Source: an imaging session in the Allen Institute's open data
# One motor cortex neuron moves the water port, and another notices

For 18 minutes, a single neuron in a mouse's motor cortex controlled a motorised water port. The most regular task signal in the recording, however, came from a different cell. This second neuron was silent at rest and had no control over the port. It answered the port's movements, down to single steps of 0.7 mm, within about 0.2 seconds.

An imperfection in the apparatus made that visible. The trigger level lay so close to the controlling neuron's baseline that measurement noise kept nudging the port forward. The mouse therefore received many small movements that it had apparently not commanded. These accidents separate a cell that shares a command from a cell that registers the result. They show that part of what looks like a sequence inside motor cortex probably passes through the outside world.

## The circuit and the experiment

Layer 2/3 of motor cortex sits between sensation and action. Its excitatory cells project strongly to the output neurons of layer 5, and the whisker part of motor cortex is densely innervated by touch cortex (Hooks and colleagues, 2011; Sreenivasan and colleagues, 2016). In natural movement, commands and their sensory consequences overlap. A brain-computer interface simplifies this, because the experimenter decides which cell is the command.

Here a head-fixed, five-month-old female mouse expressed the calcium indicator GCaMP6s in excitatory neurons. Twenty-two hand-picked cells were followed about 19 times a second, 125 µm deep in primary motor cortex, though not necessarily in its whisker part. One was the conditioned neuron. Each trial began with the port withdrawing, followed 0.18 s later by a tone. When the conditioned neuron's fluorescence exceeded a threshold, raised slightly after the third trial, the port stepped closer. Nine steps within ten seconds brought the port within reach, and the first lick released water. The next trial waited until the conditioned neuron was quiet.

The mouse won 44 of 80 trials, taking a median of 4.0 s. Published work on this task finds that mice improve over tens of trials and that the conditioned neuron changes more than most of its neighbours (Daie and colleagues, 2026, preprint).

This session had an extra ingredient. The rig scheduled 1 to 5 s of blue light between trials, during which the cells could not be seen. The mouse had received a virus whose contents are not recorded, so what the light was meant to act on is unknown. Before the task came four minutes of rest and two minutes with similar blackouts, called "light only" below.

Activity is given as the percentage rise in fluorescence above a cell's baseline. All cells share a background glow, probably from surrounding axons and dendrites. It is subtracted from the cell responses, except in measures of the conditioned neuron's bursts, since the port saw that signal uncorrected. All results come from this one session in one mouse.

## 1. The conditioned neuron wins with bursts, which come in spells

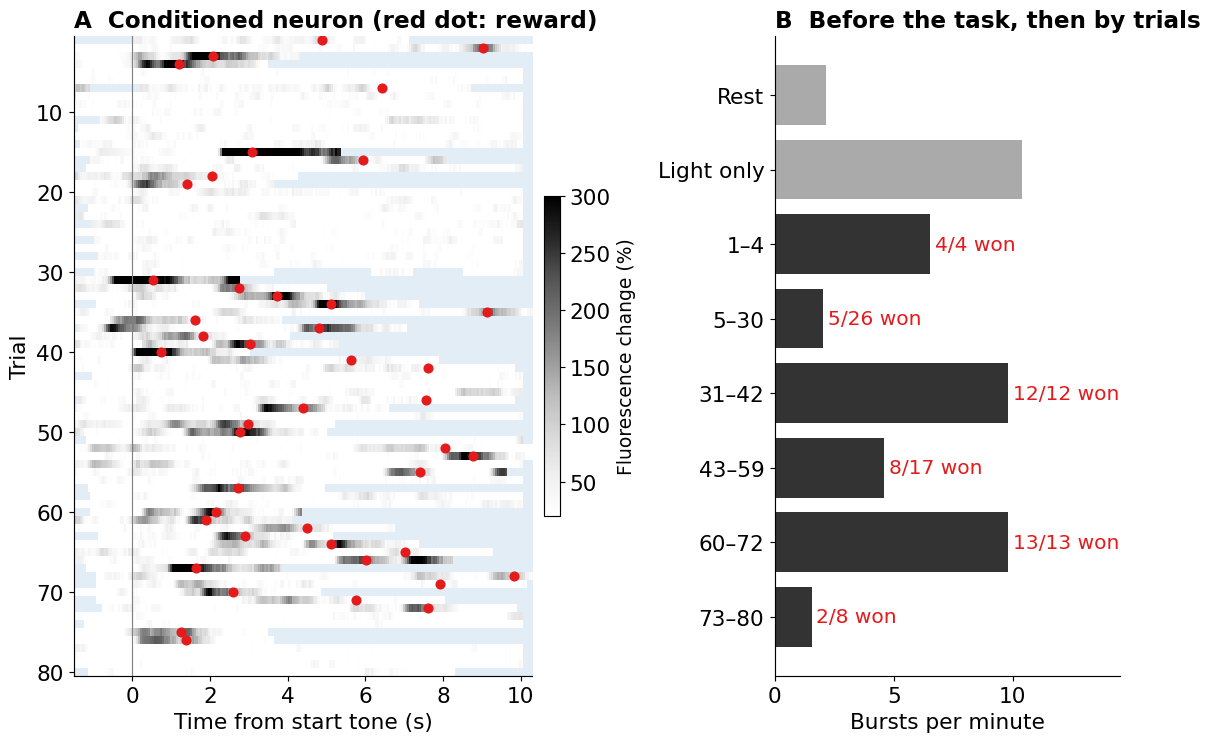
The conditioned neuron was quiet most of the time and produced 67 bursts, defined as rises above 100%. The median burst peaked at 220% and lasted 1.8 s. A burst occurred in 40 of the 44 won trials and in only 2 of the 36 lost ones. The port typically arrived 1.1 s after the decisive burst began. Panel A shows each trial as a row, with pale blue marking time that was unseen or after the trial.

Success came in runs. A win followed 73% of wins but only 31% of losses, far more clustering than in shuffled trial orders (p < 0.001). The mouse lost eleven trials in a row, from the 20th to the 30th. When the light ended after trial 30, the conditioned neuron was already firing. It continued for 12 s, reaching 740%, which earned nothing and only delayed the next trial. Twelve straight wins followed. A second run of thirteen came later, and six of the last eight trials were lost.

Was this learning? Some numbers say yes. The win rate rose from 30% in the first 30 trials to 70% afterwards. Bursts beginning in mid-trial, where they were useful, rose from 0.8 to 6.8 per minute. Bursts between trials barely changed, from 4.3 to 5.2 per minute, although only nine of those could be counted from their onset.

Other numbers urge caution. A mouse that merely drifted between good and bad spells would show as large a jump, at some point, in about 9% of sessions. Bursts did not grow over the session. The neuron also burst 10.4 times a minute in the short light-only period, before the task began. That rate, based on twelve bursts, matches its 9.8 per minute in both winning runs and far exceeds its 2.2 at rest.

The neuron thus moved within a range it already had. A plausible mechanism is that the mouse found, lost and found again a posture, movement or state of alertness that drives this cell. The session does not demonstrate a lasting change in the circuit.

## 2. A second cell registers steps that no burst commanded

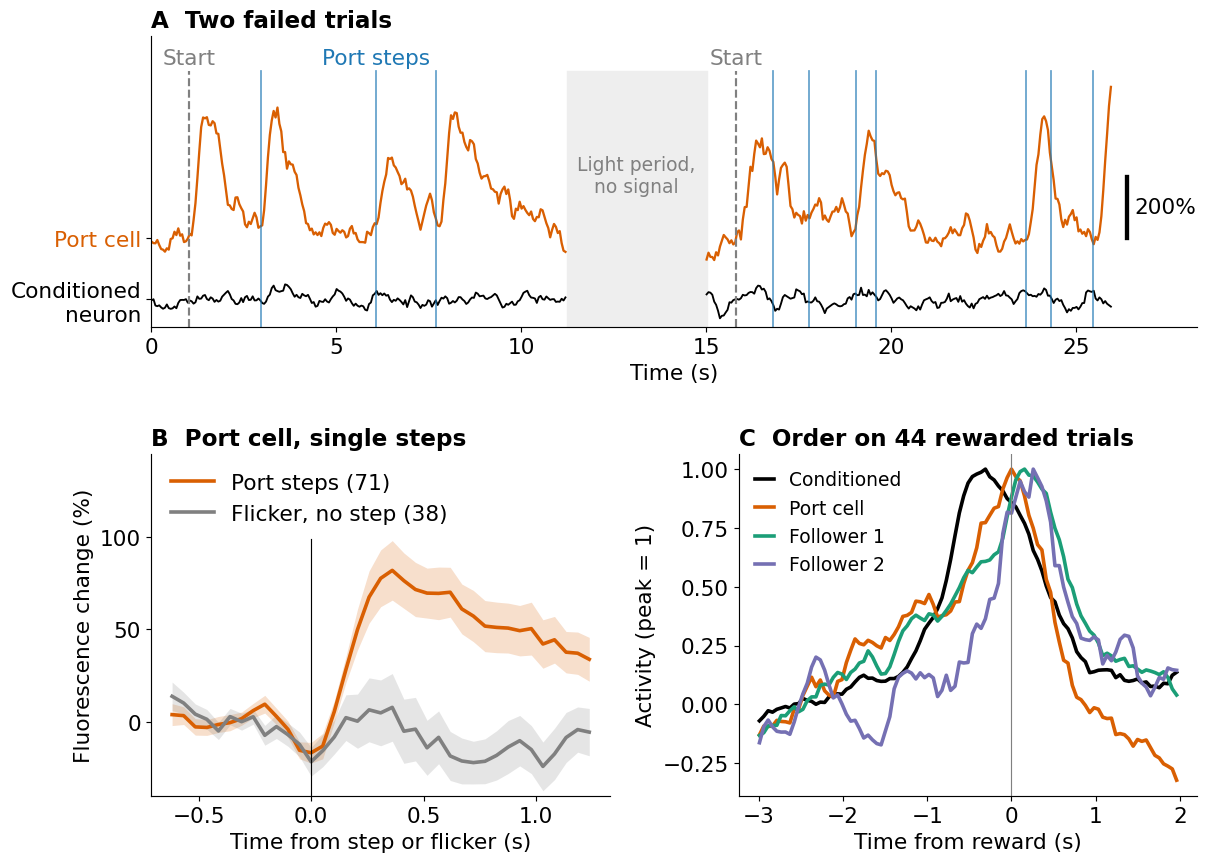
Outside bursts, the conditioned neuron's noisy signal still flickered above threshold in 7% of images. As a result, 44% of all port steps occurred without a burst, and even a lost trial typically contained three or four steps.

Seventy-one of these steps were well isolated from bursts, licks, trial starts and preceding steps. One neuron, here called the port cell, answered them with a mean rise of 61%, or 45% when no second step followed. Its response reached half height at 0.18 s and peaked near 80% at 0.36 s. It exceeded 50% after 44% of the steps. Panel A shows two lost trials from its most responsive period, with the conditioned neuron flat beneath it. Two other cells, here called followers, answered far more weakly, by about 10% and 20%, and the shared background rose by 6%.

The session also supplied a control. On 38 occasions the conditioned neuron's signal flickered above threshold but the port did not step. The port cell then changed by −7%, which is no response (difference from real steps, p < 0.001; panel B). Licking cannot explain the step response, because these steps had no licks nearby. Brain displacement, though only coarsely sampled, was no larger after steps than at other times, and accounted for about 4% of the cell's variance.

The port cell produced 81 large transients in 14 usable minutes of the task. It produced none in the five usable minutes before the task. A survey of spontaneous activity would have listed it as silent.

The likely mechanism is sensory input. In the published version of this task, a pole on the port lets the whiskers track its position, and input from touch cortex would fit the short delay. The motor's sound, or a quick twitch in reaction to the step, would fit too. What the data establish is that the cell responds to the port's movement or to something that promptly follows it.

## 3. The port cell follows the conditioned neuron only when the port moves

On won trials, four cells peaked in order (panel C above). The conditioned neuron came first, about 0.3 s before the reward. The port cell peaked at the reward, and the two followers about 0.15 and 0.25 s after it. Adjacent peaks are too close to rank firmly, and the last cell's response was the least reliable. Still, the pattern resembles activity spreading from the conditioned neuron through local synapses.

For the port cell, that reading fails. When the conditioned neuron was active during a trial and so moved the port, the port cell averaged 117%, against 60% when the conditioned neuron was quiet. Between trials the port stayed still, and the corresponding values were 2% and 3%. The port cell also ignored the conditioned neuron's bursts at rest.

Prediction of held-out trials gave the same answer. Trial starts alone explained 12% of the port cell's variance. Adding the conditioned neuron's activity left this at 12%, whereas adding the port's steps raised it to 21%.

The followers are less clear. For the first, the conditioned neuron brought the explained share to 3% and the steps brought it to 17%, but reward and licking, which come just after the fastest steps, reached 11% without them. This cell also remained correlated with the conditioned neuron between trials (0.27), so the two probably share some input. Steps explained only 4% for the second follower. Nor did the loop clearly feed itself: a burst followed 7% of isolated steps within a second, compared with 5% of comparable moments without a step.

The interface therefore linked the conditioned neuron and the port cell, which were otherwise nearly independent. Other work shows that the form of sensory feedback can decide whether mice learn such an interface (Abbasi and colleagues, 2023). The port cell could be one place where the consequences of a command return to motor cortex. Whether the mouse used its signal is unknown.

## 4. The port cell's responses come and go, but stay strong through a losing run

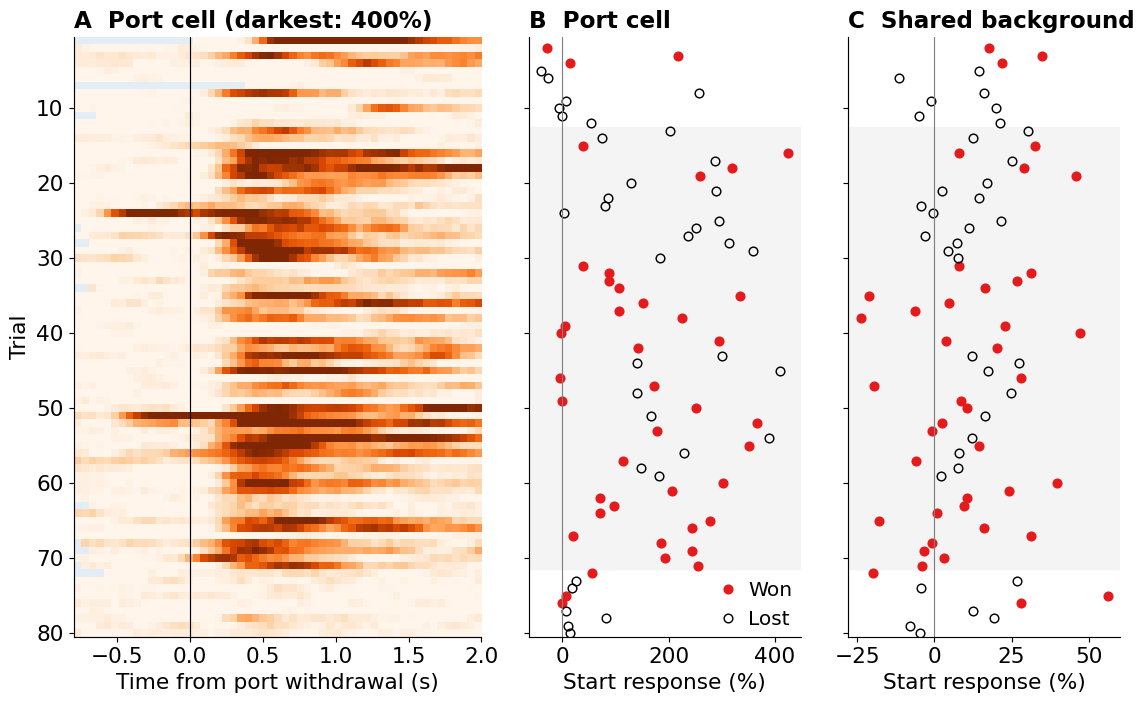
Five of the 22 cells responded at trial start. The port cell led by far, averaging 151%. The two followers, the conditioned neuron and one further cell gave 24% to 48%, although the wait for quiet before each trial may inflate the conditioned neuron's value. The port cell reached half height 0.21 s after the port began to withdraw, when the tone had barely begun. This is almost its delay after a forward step, so withdrawal is the likelier trigger. The cell appears to respond to movement in both directions, and its response did not depend detectably on how far the port had to travel back.

Its sensitivity changed sharply during the session. It fired strongly on the very first trial, but in trials 2 to 12 it responded to only 3 of 10 measurable starts, averaging 44%. In trials 13 to 71, it responded to 51 of 59, averaging 188%. In the last nine trials, it responded twice and averaged 24%. These boundaries were chosen after seeing the data, but so strong a block almost never arose in shuffled trial orders (p < 0.001). Responses to single steps followed the same course, at 15%, 80% and 23%, although the last value rests on only six steps.

The cell had not slipped out of view. Its response was unrelated to focal depth, and it still gave a 330% transient near the end. The surrounding tissue had not stopped responding either: the shared background rose by 13%, 11% and 12% at trial start in the three periods.

Surprisingly, the response did not predict a trial's outcome. It averaged 154% at the start of won trials and 147% on lost ones. It was about 200% throughout the run of eleven losses, when single steps also drew their largest responses. During that run, this cell was registering the port well while the conditioned neuron failed to burst. A looser link with performance remains possible, since the mouse won 61% of trials in the cell's responsive period and 35% in the two weak periods (p = 0.07).

One guess is that the mouse held its whiskers where the port could touch them mainly during the middle of the session. Another is that attention opened and closed a particular input pathway. The final decline coincided with the closing losses and may reflect fading interest, although the mouse still drank all three late rewards.

## 5. The conditioned neuron has a natural partner that mostly sits out the task

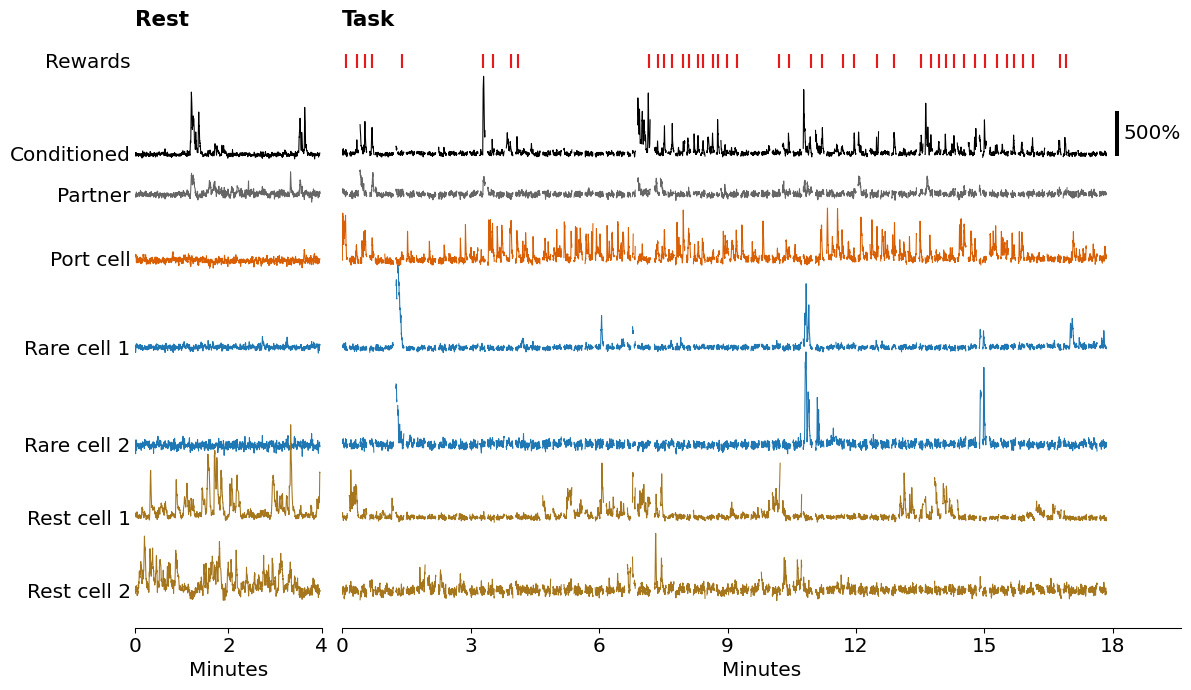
One cell did accompany the conditioned neuron without any help from the port. Their correlation was 0.50 at rest and 0.39 during the task, where time-shifted traces rarely exceeded 0.16. The partner was not a second view of the same cell. The two had independent measurement noise, and each had large transients that the other barely shared.

The partner joined about half of the 10 largest bursts, those above 400%, but only about one in ten of the smaller ones. When the conditioned neuron was active between trials, the partner averaged 54%, nearly all of it from five pauses. When it was active within trials, the partner averaged just 10%. This is the reverse of the port cell's pattern, and the partner had no reliable response to trial start or reward.

Most of the bursts that earned water thus left the neuron's closest recorded associate behind. The simplest explanation is a shared input to which the partner has a higher threshold, since the conditioned neuron's activity was somewhat weaker within trials. Yet several very large bursts within trials also left the partner quiet, so task bursts may draw on a narrower input than spontaneous ones. Ten large bursts are too few to decide.

## 6. Most cells show no clear task response, and some have other business

Seventeen of the 22 cells had no reliable response to trial start or the approach of reward. That count depends heavily on the shared background: with the glow left in, 16 cells appeared to respond at trial start instead of five. No cell became reliably more active during the two visible seconds of drinking, although the mouse licked nearly seven times a second. The background itself fell from 34% around the port's arrival to 14% during drinking. Activity in this patch thus accompanied the port's journey and arrival more than sustained drinking.

Nine of the seventeen were nearly silent, with three or fewer large transients. They also supplied the background estimate, so a weak response common to them would be missed. The other eight were clearly active on their own schedules.

Two rare cells produced the largest signals of the task, above 1,000%. One fired in essentially four episodes, together filling 2% of the usable time, and the other joined three of them. During these episodes the background rose to 71%, from its usual 18%, and sideways brain displacement, sampled only about a dozen times, doubled from 0.7 to 1.4 µm. The transients outlasted any brief jolt and were absent from most other cells, so they look like real firing. Grooming or a shift of the whole body is a reasonable guess.

The first such episode even coincided with a win. The conditioned neuron's signal averaged 40% on that trial, but only 4% once the background was removed. The surrounding tissue had probably moved the port on its behalf.

Two other cells preferred rest. They spent 24% and 28% of the rest period above 150%, compared with 9% and 2% of the task. They had already quietened in the light-only period, as the conditioned neuron became more active. A change in arousal could explain both shifts. However, cells picked for being lively at rest would also tend to look quieter later.

## What remains open

On lost trials, no cell's activity differed reliably from just before to just after the blue light, apart from a modest rise in the conditioned neuron, which is expected because it was quiet on those trials. Longer exposures did not predict the next outcome. Every pause had light, however, and the cells were invisible during it. A brief effect, or a slow one on plasticity, cannot be excluded. The mouse sat in a tube, and no running, whisker or pupil measurements were available, so the roles of movement and arousal remain guesses. The hand-picked cells also cannot give the true proportion of each type.

The firmest result concerns the loop. Within one small patch of layer 2/3, one cell issued the command and another registered its consequence, and the second kept responding through the longest spell in which the first failed. Moving the port at random, with and without whisker contact, would help reveal which sense carries that consequence back.

